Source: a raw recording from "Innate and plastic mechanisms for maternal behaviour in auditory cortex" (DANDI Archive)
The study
Pups away from the nest emit ultrasonic distress calls, and virgin females can learn to retrieve them while co-housed with a mother and litter. The authors imaged calcium in excitatory or inhibitory neurons of female auditory cortex during tones, pup calls and altered calls, at baseline, at first retrieval and 24 h later.

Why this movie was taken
It is one of many recordings made to compare sound responses across these stages. Mouse NV28 (C57BL/6), a co-housed virgin tested for retrieval every 12 h, is at the first-retrieval stage. In vivo two-photon imaging of a calcium indicator (type not recorded) in inhibitory neurons; a cell brightens as calcium rises with firing. Pitch-shifted versions of a pup call were played; the session label suggests call j1a, listed as non-prototypical, shifted by 3, 6 and 9 semitones (our reading). Sound times are not stored. One grey panel, 230 frames, 0 to 58.62 s, about 3.9 frames/s, from raw frames 504-737 of 980. A 5-frame running mean (1.3 s) and smoothing blur fast events; flickering grain is photon noise. Contrast is fixed; motion and bleaching are uncorrected; scale is unknown; orientation may be rotated or mirrored.

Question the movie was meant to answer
Do inhibitory neurons change brightness while pitch-shifted calls are played, and if so which cells, when and for how long?

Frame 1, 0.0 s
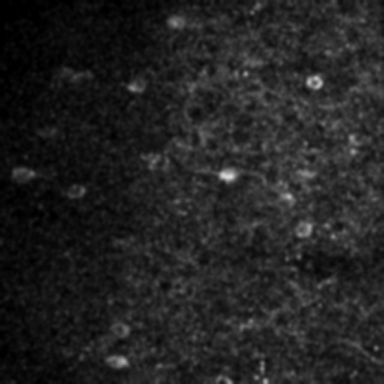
The inhibitory neurons of this female's auditory cortex are a sparse minority, and here only about a dozen cell bodies lie in focus among a mesh of fine labelled processes. Such cells release GABA onto pyramidal neurons and onto each other, and so shape how strongly, how long and how selectively cortex answers a sound. When they fire, voltage-gated channels admit calcium and the indicator brightens, usually for longer than the spikes themselves. Shifting a call's pitch moves it to other frequencies while presumably keeping much of its temporal pattern, so it tests how tightly these cells are tuned to pup calls as the virgin begins to retrieve.

Several neurons appear as rings because the indicator stays in the cytoplasm and out of the nucleus, a common sign of a healthy cell. One central neuron is bright throughout its soma and sends thin processes from opposite ends, suggesting a bipolar interneuron. Its brightness could reflect ongoing firing, but equally high expression or filling of the nucleus; one frame cannot separate these. Round dark gaps in the neuropil are probably unlabelled somata, many of them excitatory, and the larger dark patch may be a vessel. This frame is only the reference; no response can yet be claimed.

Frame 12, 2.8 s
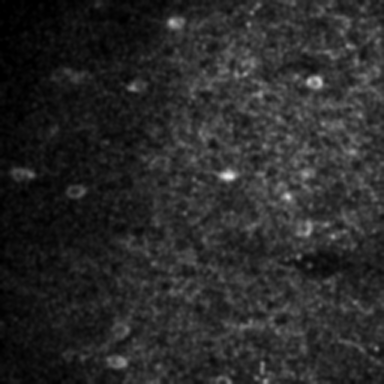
The inhibitory cell bodies show no clear firing response over these 2.8 s, but the mesh of dendrites and axons around them becomes about a third brighter, in two steps near 1.3 to 1.8 s and 2.3 to 2.8 s, across the more strongly labelled half of the tissue. Calcium entering many fine processes together could do this, as when shared synaptic input, spiking of many local interneurons or a change in arousal drives the network; a sound is one possible cause, but its timing is unknown. The ring-shaped neuron high in the mesh brightens along with it while keeping its ring, yet only regains the level it had at the start.

Tissue movement in depth is a serious alternative. The central neuron keeps its bright soma but loses sight of its thin processes, the ring-shaped neuron above the dark patch looks more open on one side, and the patch itself becomes more sharply bounded, all of which fit a slightly different optical slice. The crisper ring of one neuron in the dimmer half therefore need not mean calcium rose there. If activity caused the neuropil rise, it should fade while the cells keep their present outlines.

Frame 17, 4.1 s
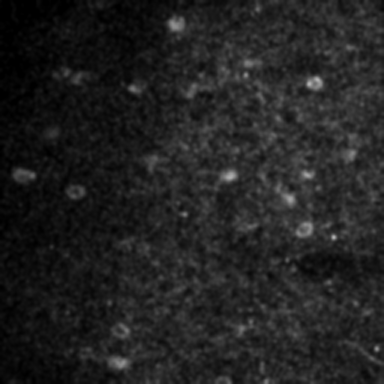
The mesh of inhibitory dendrites and axons loses its extra brightness, mostly between 3.6 and 4.1 s. Calcium being cleared after a brief shared drive could fade this fast, but the cell bodies do not keep their outlines, so the test set earlier does not support activity alone.

The neuron above the dark patch closes into a complete ring, the ring-shaped neuron near the lower edge sharpens, and several faint somata emerge within the mesh while some fine processes vanish. The central neuron dims from about 3.3 s but also becomes blunter and broader, as a soma cut at another level would. Because cells across the field change shape together, the tissue has probably shifted in depth, perhaps with the animal's movement or breathing. Movement often comes with arousal, which can itself drive cortical interneurons, so some calcium change may be mixed in. No cell yet shows a convincing response to sound.

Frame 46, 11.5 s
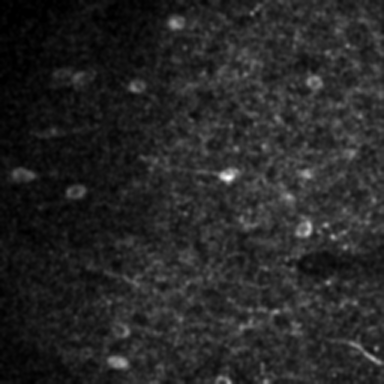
The central neuron now gives the most convincing calcium response so far. Its soma brightens sharply from about 4.6 to 6.7 s, to nearly three times its low point, and a long process on one side lights up with it. A burst of spikes would admit calcium into the soma, and spikes spreading back into a dendrite, or synaptic input there, could raise it in the process too. The process loses most of its signal by about 8.4 s, whereas the soma takes until about 11 s; thin dendrites usually clear calcium faster, and some continued somatic firing may add to the difference.

The filled neuron near the lower edge rises over the same two seconds, roughly doubling above its surroundings while keeping its outline, and stays high until about 9 s. The mesh brightens only slightly, and the other inhibitory somata show at most small changes, so a few cells are recruited together. A shifted call could be the trigger, as could spontaneous or arousal-driven firing. The tissue jolts slightly around 4.6 s, so part of the low starting point is displacement, but that would not hold two cells bright for seconds.

By 11.5 s focus has moved again: rings sharpen, a new fibre appears in the dimmer half, and the thick process near the lower edge, faint until now, becomes clear. These are not evidence of firing.

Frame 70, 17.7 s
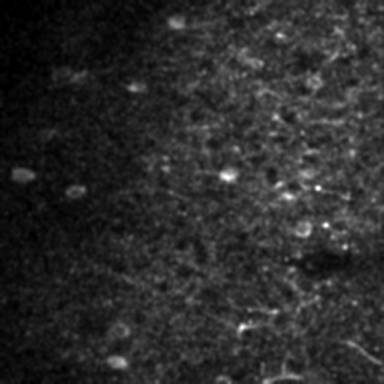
The labelled inhibitory processes now light up together. After several quiet seconds, between 16.6 and 17.7 s, many dendrites, axons and bead-like spots brighten across the strongly labelled half, including spots beside the neuron above the dark patch and a branching process at the lower edge. Several of these spots were already faintly visible and brighten in place, while that neuron and the central one largely keep their outlines. This favours calcium entry, perhaps from shared synaptic input, spikes invading axons, or arousal. Depth shift also contributes, because a ring-shaped soma in the dimmer half flattens, fibres there fade, and an arc-shaped fibre at the lowest edge is newly revealed. Most somata do not brighten strongly, so the active processes may belong to cells outside this plane.

Earlier, the filled soma near the lower edge surges again at 13.3 to 14.1 s, this time without a matching rise in the central neuron, and is back down by about 14.8 s, probably a brief burst of firing. The central neuron drifts down to about 16 s and only begins to recover at 17.2 to 17.7 s, when the mesh is already near its peak, while its process is still dim. No sound can be assigned to either event.

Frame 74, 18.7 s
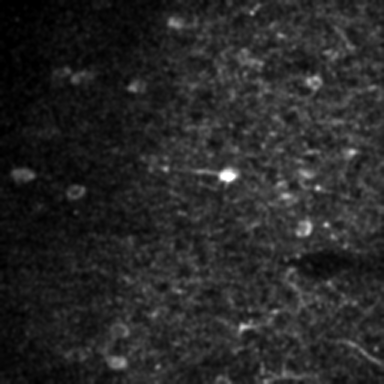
The central neuron enters a second strong calcium rise while the mesh around it goes quiet. Its soma brightens steadily from 17.9 to 18.7 s, and the same one-sided process seen at 6.7 s lights up with it, reaching toward a cluster of spots. Another burst of spikes, with calcium entering the dendrite too, probably explains this. The cell's repeated recruitment could reflect a preferred sound or its own spontaneous rhythm; without sound times these cannot be separated.

The inhibitory processes and bead-like spots lose their brightness over the same second, so the central cell is not simply following the mesh, although the soma had begun to rise as the mesh peaked and could have been recruited by the same input. The flattened ring-shaped soma in the dimmer half reopens, and other fibres appear, as the mesh fades, so the tissue is probably returning from a depth shift as well. That shift may help reveal the central cell's process and sharpen the ring-shaped soma high in the mesh, whose modest brightening is not a clear response.

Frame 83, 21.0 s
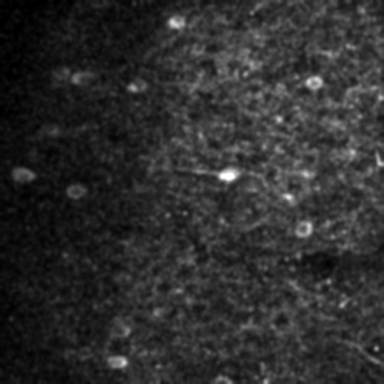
The central neuron comes partly down from its burst and then turns up again. Its soma loses about a fifth of its brightness between 19.2 and 20.5 s, while its process fades by about 20.2 s. Thin dendrites, with more membrane per volume, usually clear calcium faster than somata, though a lost focal plane could also hide the process. Part of the soma sits at the display's ceiling, so the real fall was probably larger.

From 20.5 to 21.0 s several inhibitory somata start to brighten together with the mesh, and the central cell and its process join them. The uppermost soma, the ring-shaped soma high in the mesh, the ring above the dark patch and the faint cell on the far side of the strongly labelled tissue all rise, while the mesh gains about half again around and above the central cell and less below the dark patch. Shared input, arousal or a sound could recruit a local group this way. The two ring-shaped cells keep their outlines as they brighten, which favours calcium entry. A less distinct dark patch and a hooked fibre appearing at the edge show that a depth shift contributes too. No sound response can be assigned.

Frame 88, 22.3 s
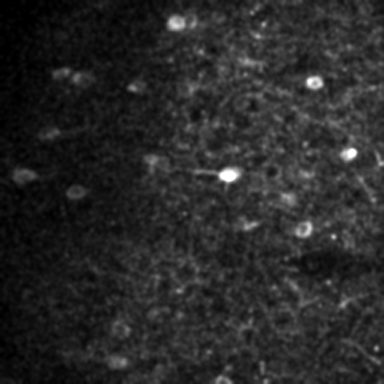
The clearest group event so far recruits at least four inhibitory somata together with the mesh. The uppermost soma, the ring-shaped soma high in the mesh, the ring above the dark patch and the previously faint far-side neuron all peak between about 21.5 and 22.0 s, when the mesh is also at its brightest. Above their surroundings the first three roughly double while largely keeping their outlines, so calcium entry from near-synchronous spiking is more likely than a change of slice. The far-side cell rises most, but part of that may be the soma entering the optical slice. The central neuron climbs back to its ceiling over the same second and its process brightens again.

Recruitment is still selective: the filled lower-edge soma dims instead. Such group firing could follow shared excitatory input, arousal or a sound, and would deliver a brief pulse of GABA to the surrounding circuit. The mesh dims after about 21.5 s and the ring-shaped cells begin to fall by 22.3 s, whereas the far-side and central somata stay high longer.

Focus is shifting too: a second soma appears beside the uppermost one, another emerges near the end of the central neuron's process, and the spots below the central cell blur. None of these cells can be tied to a sound.

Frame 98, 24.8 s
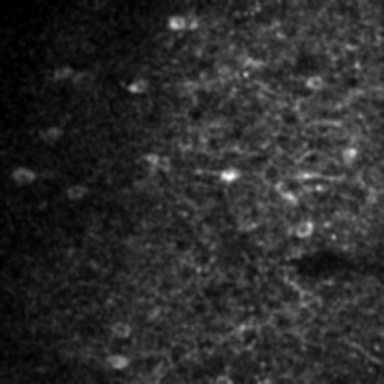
The inhibitory group comes down from its shared event. The ring-shaped soma high in the mesh loses much of its brightness by 23.6 s while keeping its ring, as expected when firing stops and calcium is pumped out, so its earlier brightening probably included real calcium entry. The ring above the dark patch returns to its starting level by about 23 s. The far-side and uppermost cells fall to about 23.0 s and then hold a plateau to 24.8 s, perhaps through continued firing, but the far-side outline changes from compact to rounder, so the test set earlier is only partly met.

The central soma falls steeply between 22.8 and 23.6 s, just as the tissue jolts and its fine structure changes abruptly, so displacement probably adds to clearance. It does not keep fading: by 24.8 s it has recovered slightly.

From about 24.1 s the mesh brightens again, with several dendrites or axons and a long process beyond the central cell becoming clear by 24.8 s. Shared local input or spiking of nearby interneurons could fill these processes with calcium, but new fibres and changed outlines also suggest a depth shift. No sound can be assigned.

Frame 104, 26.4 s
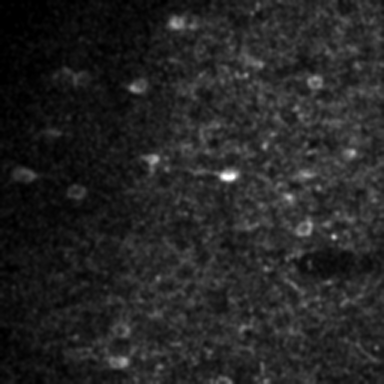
The central neuron gives a smaller, brief rise that follows another brightening of the mesh. Its soma brightens gradually to a peak at about 25.9 s and is already declining by 26.4 s, while the process facing the dimmer half becomes longer and clearer, as if calcium also rose in that dendrite. The inhibitory mesh peaks first, at about 25.1 s, and has lost most of its extra brightness by 26.4 s. That is the order seen at 17.7 to 18.7 s, so shared input reaching the processes and then driving the soma remains possible. Some of the same fibres light up as at 17.7 s, which could mean the same axons and dendrites are active again, or that the tissue has returned to the same displaced slice.

This rise is less secure than those at 6.7 and 18.7 s, because the soma also flattens. A soma near the end of the central neuron's process brightens at about 25.6 s with much the same outline, perhaps a brief burst. The ring-shaped soma high in the mesh closes into a complete ring without a surge, a ring in the dimmer half sharpens, and the dark patch gains a firmer edge, so depth is shifting. The far-side soma keeps fading, which fits calcium clearance plus some loss of focus. No sound can be assigned.

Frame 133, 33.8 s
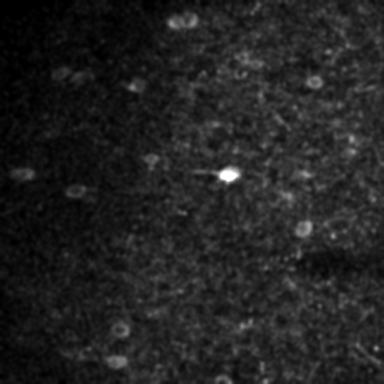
The central neuron rises to high calcium again and stays there for about five seconds. After falling by about a fifth to a low at 27.0 s, its soma brightens strongly by 28.9 s and sits at the display's ceiling from about 31 to 33.3 s, with a small decline by 33.8 s. Prolonged or repeated spiking would keep calcium topped up this way, though slow clearance and saturation hide the exact pattern. The mesh hardly changes as this episode starts, so shared input across the local processes is not needed to launch it. The process facing the dimmer half remains visible but shortens by 33.8 s, as if calcium clears first from the dendrite or the process leaves focus.

The second uppermost soma is the only other one to brighten over the same seconds, from about 27 to 32 s, and then to fade. Because this cell comes and goes with the optical slice, co-activation is possible but unproven; the other inhibitory somata show no sustained surge. The weaker central soma near 30 s need not mark a pause between bursts: the tissue is briefly displaced, the ring-shaped soma high in the mesh fills in and fibres above the central cell become a compact spot. The downward process is longest then, so its visibility depends at least partly on focus. A shifted call or internally driven firing could underlie this episode.

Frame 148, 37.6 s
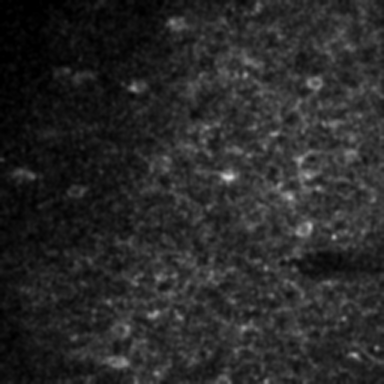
The central neuron leaves its long high-calcium state. Its soma fades steadily from about 34.3 to 36.9 s, as expected when sustained firing stops or slackens and pumps clear the calcium. Its process weakens too, leaving only a faint trace. The soma also shrinks to a flatter core, so some of the loss is probably focus rather than clearance, and the decay cannot be read as a clean time constant.

The inhibitory mesh does the opposite, brightening mainly between 36.9 and 37.6 s across the strongly labelled half, including below the dark patch, while the central cell stays low. Shared synaptic input or arousal could load these fine processes with calcium. But a curved fibre newly appears beyond the central cell, and a depth shift was already under way: by about 35.8 s the second uppermost soma had vanished and the soma near the end of the central process had blurred. Local activity is therefore possible but unproven. No other soma shows a clear surge.

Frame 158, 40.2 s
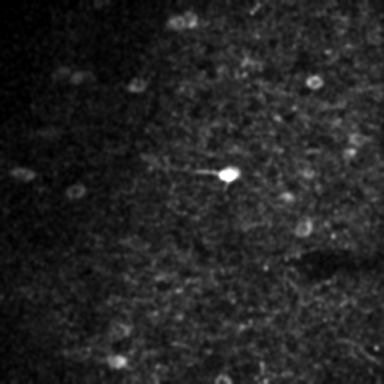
The central neuron fires strongly again, probably in a dense burst. Its soma brightens slowly at about 38.1 s, steeply between 38.4 and 38.9 s, and remains at the display's ceiling through 40.2 s. The process facing the dimmer half lights up and lengthens with it, then shortens by 40.2 s while the soma stays high, fitting calcium entry into a dendrite that clears faster than the soma.

The inhibitory mesh peaks first, at about 38.4 s, and fades over the next second as the central cell peaks, the same order as at 17.7 to 18.7 s. Shared input could recruit this cell after the processes around it, but tissue movement accompanies both episodes: the second uppermost soma returns by 39.4 s, and the curved fibre beyond the central cell is lost.

Other cells join briefly. The ring-shaped soma high in the mesh and the far-side soma rise by well over half above their surroundings, peak near 39 s with much the same outlines, and fall by 40.2 s, so a weaker version of the 21.5 s group event is likely. The filled lower-edge soma brightens about a second later, near 39.5 to 40 s, as if it were driven separately. Changing focus still limits the sizes of these rises, and no sound can be assigned.

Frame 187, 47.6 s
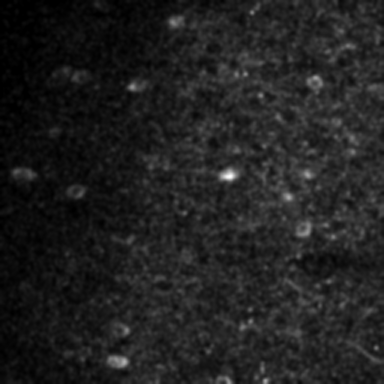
The central neuron's calcium stays high for several seconds after its burst, then falls. Its soma dips at 41.5 s, recovers to a second peak near 43.0 s and fades most between 44.0 and 45.6 s. Further spiking probably topped up the calcium before firing slackened and pumps cleared it. The dip coincides with a brief displacement of the tissue and changed outlines in other somata, so it may be mostly movement. The process shortens by 41.5 s, becomes moderately visible again from about 42 to 44.5 s with the soma's second peak, and almost disappears as the soma fades. The soma's low near 46 s also falls during a small displacement, so its partial recovery by 47.1 s cannot be called a new burst.

The filled lower-edge soma dims by 41.5 s, surges to a peak at about 44.0 s with its outline preserved, and is mostly back down by 46 s: probably another brief burst, and one that comes as the central cell is starting to decline. The ring-shaped soma high in the mesh is lower by 41.5 s and stays so, supporting a calcium rise near 39 s. The far-side soma also fades, but loses its outline. The second uppermost soma vanishes, partly returns at 45.1 s and vanishes again, so focus is still shifting. No sound can be assigned.

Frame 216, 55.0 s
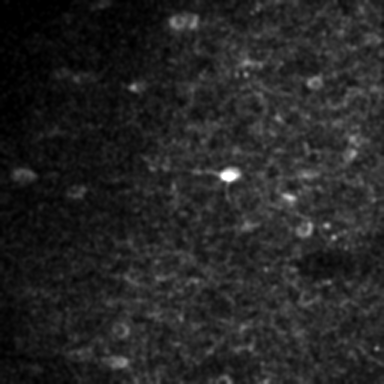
The central neuron enters another sustained high-calcium episode, probably from prolonged or repeated spiking. Its soma creeps upward from about 49 s, brightens most clearly between 50.2 and 52.7 s, and stays near the display's ceiling with small fluctuations through 55.0 s. The process facing the dimmer half is only slightly above its resting visibility at 48.9 to 50.2 s and brightens mainly at about 52.2 s, together with the soma, so there is no good evidence that the dendrite loads first. Unlike in some earlier episodes, the process is still visible late.

The inhibitory mesh has a small peak at 48.9 s, about a quarter above its quiet level, and is back down while the soma makes its main rise. The order resembles that at 40.2 s, but the gap is longer and the soma's start more gradual, so one driving the other is less convincing here.

The tissue is also shifting in depth: the second uppermost soma returns from about 51.2 s, ring-shaped somata in the dimmer half blur and the filled lower-edge soma flattens as it dims. The downward process may therefore reappear through focus as well as calcium. The far-side soma re-emerges with a changing outline, leaving its firing uncertain. No sound can be assigned.

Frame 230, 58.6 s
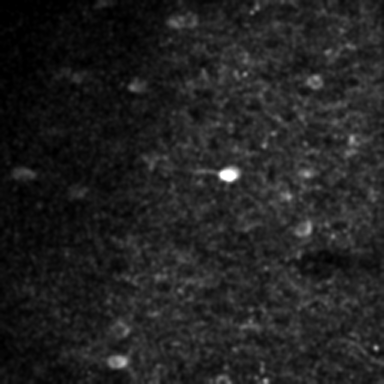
The central neuron renews its calcium rise rather than simply decaying. Its soma loses about a quarter of its brightness to a low at about 55.8 s, then climbs back to the ceiling by 57.3 to 58.1 s as the process facing the dimmer half thickens, probably through further spiking. Calcium is still high when the movie ends, so this episode's duration is unknown.

The inhibitory mesh brightens as the soma dips, peaking near 56.0 s, and fades as the soma recovers, resembling the order at 17.7, 25.1 and 38.4 s. Shared input followed by selective recruitment is possible. Some of the fibres that appear are the ones seen at 17.7 and 25.1 s, while the uppermost pair of somata changes outline, so a repeated shift to the same slice could produce the dip, the fibres and part of the mesh rise together. The ring above the dark patch also brightens around 56 s. The filled lower-edge soma rises from about 56 s to a peak near 57.8 s without losing its general outline, probably another burst.

Over the minute, the central neuron is the most clearly active cell, with repeated rises lasting seconds. Without sound times, its activity cannot be called a response to pitch-shifted calls.

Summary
Inhibitory neurons release GABA onto pyramidal cells and onto each other, shaping how cortex answers sound; calcium entering during their spikes brightens the indicator. Activity here is uneven. The central, probably bipolar, neuron dominates. Its soma rises strongly at 4.6–6.7 s, 17.2–18.9 s, 27–31 s, 38.1–39.4 s and about 50–52.7 s, with renewed rises near 22, 43 and 57.5 s and a smaller one at 25.9 s. Several stay high for seconds, probably through repeated spiking.

Other cells do more than a single-cell reading suggests. The filled lower-edge soma surges with the central cell at 4.6–9 s, then at 13.8, near 40, at 44.0 and near 57.8 s, mostly on its own schedule. At 21–22 s the ring-shaped cell high in the mesh, the ring above the dark patch, the uppermost and far-side cells brighten with the mesh in the movie's one strong group event; a weaker version follows near 39 s. The mesh itself peaks near 3.3, 17.9, 21.5, 25.1, 38.4, 48.9 and 56 s. Depth shifts and brief displacements accompany many of these changes and limit readings of faint cells and fibres.

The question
The movie answers this partly. It shows which inhibitory cells change, when, and roughly for how long, but not whether sound causes it, because sound times are absent. The central neuron is the secure case: its episodes last about three to seven seconds, with ends blurred by clearance, averaging and saturation. It is much brighter at 58.6 s than at 0.0 s, while several other cells are no brighter or dimmer; the slice is not identical, but a shift alone would hardly favour one soma so strongly. The lower-edge cell is probably active too, and the group event at 21–22 s is likely to be calcium because the two ring-shaped cells and the uppermost cell largely keep their outlines. Far-side and second uppermost cells remain tentative. Tuning to 3, 6 or 9 semitones cannot be judged.

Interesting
1. The central neuron's main rises begin roughly 10–13 s apart. In four of five other recordings from this dataset, covering this mouse and another, tissue-wide brightening clusters on a grid of about 5.1 s, which looks like a stimulus schedule. Here neither the mesh nor the central cell shows significant locking to that grid. Slow arousal cycles, an intrinsic rhythm or sparse, irregular responses may fit better. Confidence is moderate for the spacing and low for the cause. Compare rise times with sound logs, pupil size and silent recordings.

2. The inhibitory mesh peaks about half a second to two seconds before the central soma at about 17.9, 25.1, 38.4 and 56 s, and at 21.5 s, but not before the rise at 27 s. In striatal cholinergic interneurons, mesh signals also precede somatic ones and were attributed to the collective spiking of the cells rather than to synaptic input [PMC6338468], so the mesh here may report many unseen interneurons. Against that, the same fibres recur at 17.9, 25.1 and 56 s, as they would if the tissue returned to one displaced slice. In mouse auditory cortex, small whole-body twitches accompany arousal-linked activity [PMC13326863], so movement and firing may come together. Confidence is low. Volumetric imaging with a calcium-insensitive reference fluorophore and movement tracking would separate these.

3. The central neuron's process facing the dimmer tissue brightens with several rises and often fades before the soma, most clearly after 6.7 s, while the opposite process, visible at 0.0 s, is not evident at 58.6 s. This could mean faster dendritic clearance or compartment-specific calcium, or a change of slice. Among calretinin cells of mouse visual cortex, bipolar ones are mostly VIP-positive [PMC6098074], and VIP interneurons often inhibit other interneurons, but identity here is a guess. Confidence is low to moderate. Fast imaging of both processes, followed by VIP staining, would test it.

